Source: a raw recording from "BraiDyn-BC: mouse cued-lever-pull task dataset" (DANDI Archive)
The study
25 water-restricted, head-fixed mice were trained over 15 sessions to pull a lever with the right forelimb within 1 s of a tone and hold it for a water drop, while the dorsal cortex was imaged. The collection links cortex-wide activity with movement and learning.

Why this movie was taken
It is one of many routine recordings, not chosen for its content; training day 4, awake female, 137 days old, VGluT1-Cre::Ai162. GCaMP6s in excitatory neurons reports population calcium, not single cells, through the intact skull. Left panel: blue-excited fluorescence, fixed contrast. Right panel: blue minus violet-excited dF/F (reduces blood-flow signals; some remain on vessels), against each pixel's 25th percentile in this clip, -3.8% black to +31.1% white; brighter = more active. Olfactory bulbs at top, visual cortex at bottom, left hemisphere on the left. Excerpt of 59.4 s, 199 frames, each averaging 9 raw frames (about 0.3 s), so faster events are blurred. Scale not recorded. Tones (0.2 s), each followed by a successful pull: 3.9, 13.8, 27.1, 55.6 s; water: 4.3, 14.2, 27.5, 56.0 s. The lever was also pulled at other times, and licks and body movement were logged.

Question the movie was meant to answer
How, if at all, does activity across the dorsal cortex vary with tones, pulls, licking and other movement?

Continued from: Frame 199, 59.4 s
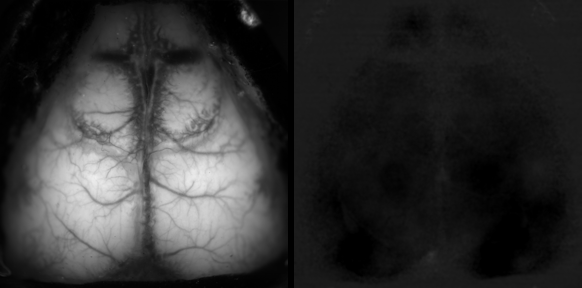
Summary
Excitatory neurons in the dorsal cortex work as linked networks, coupled by thalamic, corticocortical and callosal axons. GCaMP6s reports their summed firing.

A somatomotor network (frontal, lateral face and limb cortex) was active on both sides at 0.0 s and silent by 1.2 s. It returned with all four rewarded pulls (about 4, 14, 28 and 56 s) and without tones at 9.6–10.8 and 44.4–44.7 s. All these bouts coincided with lever pulling and licking and waned within about a second of their end. Frontal activity usually faded first; limb patches lasted longer, probably driven by body feedback. Posterior visual cortex often, but not always, outlasted the bouts, as at 11.7 s.

Between bouts, another pattern appeared, with limb cortex dark and midline or posterior cortex relatively active (25.5 and 46.8 s). Three surges of about 1–1.3 s, at 25.8, 40.8 and 47.1 s, recruited midline and posterolateral cortex while limb cortex lagged. A smaller, visual surge at 31.8 s coincided with an uncued pull. The clip ended in a widespread low, deepest in visual and right limb cortex (59.4 s). The olfactory bulbs tended to follow cortex about 0.6 s late.

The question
The movie answers it partly. Somatomotor activity rose with every tone-and-pull and stayed high while the lever was held and the mouse licked. Across the minute, body movement in 2 s bins went with activity in limb, face and frontal cortex (r about 0.74–0.87) but only weakly with medial frontal, retrosplenial and visual cortex (about 0.3–0.4). Uncued pulls with licks gave similar bouts, so movement or arousal, rather than the tone, is the likely main drive. In this mouse's day-6 recording, 11 missed tones gave no early response above chance, whereas its one rewarded pull did. Brief pulls without licks usually brought only weak activity here, so a pull alone is not enough. The three main surges had neither a preceding cue nor a rewarded pull, although a brief pull began 0.4 s after the third.

Tone, pull and first licks fall within about 0.3 s, one frame, and water follows within 0.4 s of the tone, so their contributions cannot be separated. Left-sided limb emphasis appeared in trials 3 and 4 and with the uncued pulls at 31.9 and 33.7 s, but not in trials 1 and 2, so a right-forelimb signature is suggested, not proven. Four successful trials cannot show learning or compare failures.

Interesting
1. The surges spared limb cortex. Its patches stayed dimmest or below their surroundings at onset, then partly filled; in the 40.8 s surge, face and frontal motor cortex was spared too. Similar limb-dark patterns and surges appear in this mouse's mostly still day-6 recording. Local inhibition or missing thalamic drive could hold limb cortex down. I am confident of the pattern, but not the cause; the 53.4–54.6 s limb-dark state led to no comparable surge. Some GCaMP6 lines show epileptiform events exceeding 10% in wide-field signals, but those are brief, stereotyped and recur at about 0.1–0.5 Hz (PMC5604087), whereas these are rarer and vary in site. Electrophysiology would exclude them; body video, pupil tracking and interneuron or thalamic recordings would test the rest.

2. The olfactory bulbs trailed cortex: low at surge onset, then rebounding after all three, and bright as cortex quietened at 11.7 s. A lag of about 0.6 s (r about 0.7) also holds in this mouse's day-3 recording, but hardly in the stiller day-6 one. Sniffing that follows movement or a slow blood signal could explain it. Confidence is moderate for the pattern and low for the cause. Recording respiration and imaging calcium-insensitive GFP controls would help.

3. Cortex often dipped below baseline after strong activity, notably at 42.0 and 59.4 s. The dip tracked prior recruitment well after the last bout but poorly after the surges, and weakly recruited limb cortex dipped as low at 42.0 s. Inhibition, potassium currents, lost shared drive or delayed blood flow could cause it. Confidence is low; electrophysiology with separate haemodynamic measurements could decide.

